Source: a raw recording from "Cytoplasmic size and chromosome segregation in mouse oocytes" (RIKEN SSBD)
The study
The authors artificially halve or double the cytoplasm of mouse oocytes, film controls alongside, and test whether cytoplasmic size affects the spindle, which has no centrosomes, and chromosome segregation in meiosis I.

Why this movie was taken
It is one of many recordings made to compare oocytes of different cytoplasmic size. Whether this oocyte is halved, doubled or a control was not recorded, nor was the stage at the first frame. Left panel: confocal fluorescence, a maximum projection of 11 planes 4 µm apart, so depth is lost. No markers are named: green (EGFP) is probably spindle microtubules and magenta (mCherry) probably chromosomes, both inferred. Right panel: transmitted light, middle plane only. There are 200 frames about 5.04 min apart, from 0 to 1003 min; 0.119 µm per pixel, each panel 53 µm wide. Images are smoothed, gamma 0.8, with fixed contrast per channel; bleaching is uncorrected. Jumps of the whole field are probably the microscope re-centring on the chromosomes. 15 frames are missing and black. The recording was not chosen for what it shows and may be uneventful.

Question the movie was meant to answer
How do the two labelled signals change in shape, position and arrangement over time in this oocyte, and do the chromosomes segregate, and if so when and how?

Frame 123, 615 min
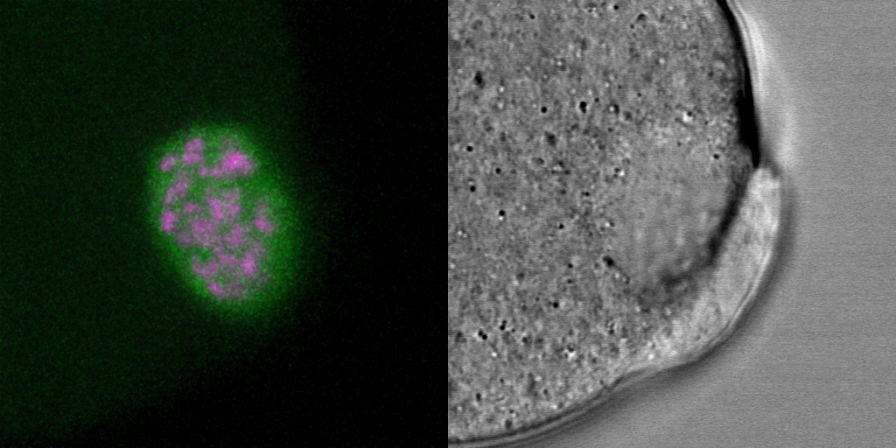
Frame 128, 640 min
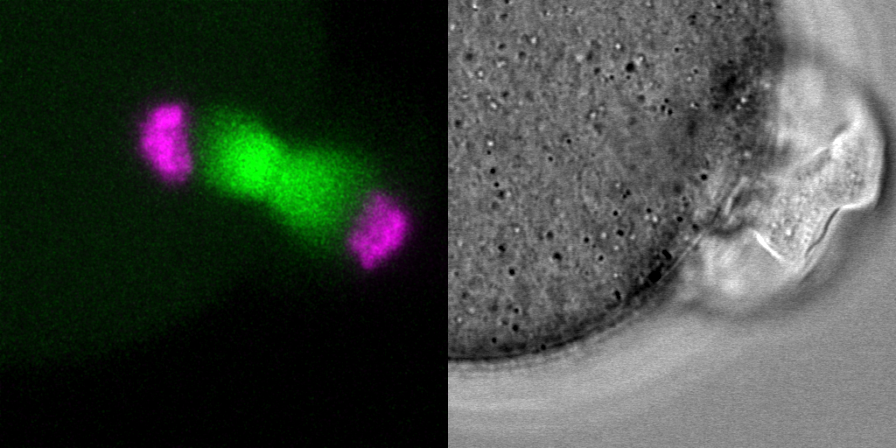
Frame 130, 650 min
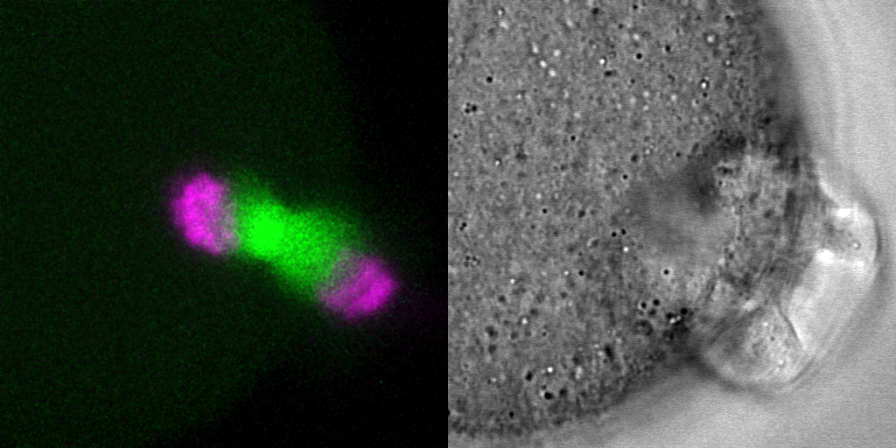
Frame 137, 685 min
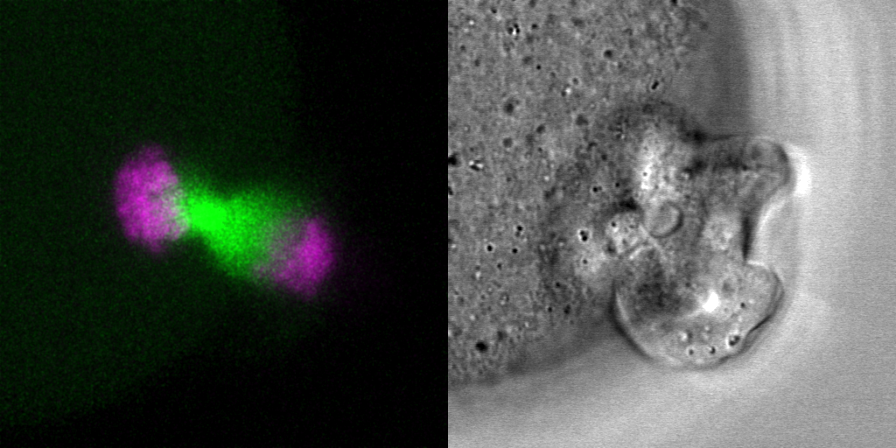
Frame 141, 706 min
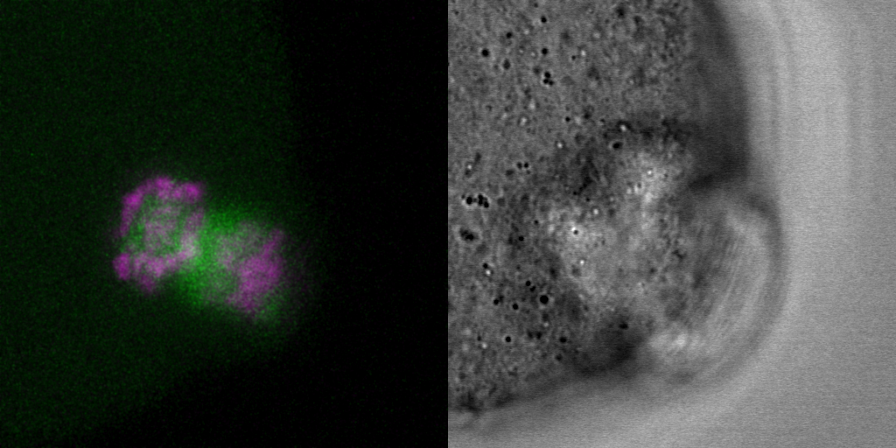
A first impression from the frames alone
The retained chromosome set widens before the midzone disperses, and its polar-body sister does not. Seen: the oocyte's set is about 9 µm across the axis at 630-655 min, about 12 µm at 685 min and 13 µm at 706 min, when it is a ring of clumps. The polar-body set stays near 10 µm and becomes a diffuse patch. Widening therefore starts while the midzone is still bright, earlier than the 706 min ring in the notes. A flat disc does not gain diameter by tilting. Inference: outward microtubule pushing for meiosis II may begin inside the retained set before cytokinesis ends, with the two sets in different local states while the neck may still be open.

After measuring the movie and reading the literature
Egg's chromosome group often widens before the bridge fades
In 3 of 4 mouse eggs, the chromosomes kept after the first division spread sideways before the leftover spindle between the two sets had half faded, and more than the set thrown out, but the fourth egg did the opposite and the cause could not be determined.

After anaphase I a mouse oocyte keeps one compact chromosome set and pushes its sister into the polar body. The first reader proposed that the kept set widens while the midzone is bright, that its sister does not, and that meiosis II pushing has begun.

The tests that would settle the cause cannot be run: there is no 3D volume, kinetochore marker, microtubule-age label or CDK1 sensor. The one available, whether width rises before green enters the set, split 2 of 4. The cause is therefore untested.

What is seen is this. In the main movie the retained set grows from 8.0 to 10.1 µm by frames 137-138 and is a 12.9 µm ring at 141. From the midzone maximum to frame 137 it gains 2.1 µm and the polar-body set 0.6 µm (slope difference z=2.8). Started later, at frame 130, the two grow almost in parallel to 136, so the contrast is modest. Midzone green has already dropped to 63% of its maximum at 130, then holds until 137 and falls below half at 138.

Across oocytes, the retained set widens more, and before midzone green falls below half, in 3 of 4: main, 3_19_L14 and 4_2_L23. It precedes a fall below 80% only in L14. In 1_31_L13 the order is reversed: the polar-body plate spreads to 12-14 µm while the retained set stays at 8-9 µm. This is a tendency in four oocytes of unrecorded treatment, nothing wider.

Could the projection produce it? Partly. The main-movie axis tilts (inter-set distance 28 to 11 µm), which inflates area, blurs the polar-body set and probably adds overlapping green. Simulated tilt does not widen a disc, and L14 and L23 have a nearly in-plane axis, so tilt alone is unlikely. Rotation of a non-circular disc was not tested. Missing frames limit timing to 5-10 min.

The best reading is ordinary loosening in interkinesis followed by prometaphase II spreading, with compartment shape adding the asymmetry (inference). L14 supports it, widening before green. Against it: green rises with width in L23 and before it in the main movie; width and green correlate in 3 of 4; L23's early widening only regains a former width; L14's is not monotonic. Early microtubule pushing remains possible.

The nearest paper opened, PMC6680117, reports decondensation about 40-80 min after anaphase I onset and then outward movement. Its timing fits, although it finds centromeres most congregated in interkinesis. Only the comparison with the polar-body set and midzone is left as possibly new. The source paper was not available beyond its abstract.

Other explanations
(a) Meiosis II microtubules already pushing inside the retained set while the midzone remains. For: green rises with or before width in 2 of 4 and correlates with it in 3 of 4. Against: L14 widens first. In L14 and L23 green in the PB set also rises although that set does not widen. About 25%; not excluded.
(b) Tilt, threshold or projection as sole cause. For: it explains part of the area growth, PB blur, and probably the main-movie green rise at frame 130. Against: width grows at all thresholds including an absolute one, repeats with an in-plane axis (L14, L23), and tilt does not widen a simulated disc. A non-circular disc turning about the spindle axis was not simulated and could change width. About 10%.
(c) As a contributor to the asymmetry: different cell-cycle state in the two compartments. For: retained set leads in 3 of 4. Against: reversed in L13; no CDK1 sensor. About 20%, untested.
(d) As a contributor to the asymmetry: compartment shape and confinement. For: the L13 PB plate is a thin sheet at the polar-body edge, 12-14 µm wide, while the retained set stays 8-9 µm. About 50%, untested.
(c) and (d) may coexist with each other and with the best explanation.

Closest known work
PMC6680117 (opened, passages read) is nearest: 3D live tracking of 6 mouse oocytes from anaphase I to metaphase II, 5 min frames, H2B-mCherry and CENP-C-EGFP. Same: compact telophase set, diffuse interkinesis chromatin, then individualisation and spreading. Differs: in the passages read there is no comparison with the polar-body set, no timing against the midzone, and centromere positions rather than outline width. What is left as new is only the two-set comparison.
PMC7253481 (opened, passages read; same laboratory, EGFP-Map4 and H2B-mCherry): meiosis II spindle bipolar within 0.1±0.1 h of MII entry; no two-set comparison in those passages.
PMC4418673 (abstract only): oocytes enter meiosis II without interphase.
PMC3179692 (abstract only): chromosome-induced polar body extrusion; set width not mentioned.

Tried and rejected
- My first draft said early widening comes with almost no green in both in-plane movies. One rule applied to all four supports this only in L14 (and by one frame in L13); withdrawn.
- My first draft said the PB set in the main movie clearly widens; that window began at its minimum. From the midzone maximum it gains only 0.6 µm.
- Set area as main measure: rejected, simulated tilt inflates it.
- Peak midzone green: clipped; integrated green used, a lower bound.
- Chromatin texture computed, not used, because depth blur differs between sets.
- A check failed on a missing module.
- Frame 113 of L14 (another polar body enters) and late L23 frames left out.
- Slope errors treat frames as independent, so z values are optimistic; windows in a check were chosen by eye, those in a check by one rule written after seeing the data.
- Could not be run: 3D volumes, kinetochore positions, microtubule age, CDK1 state, neck openness.

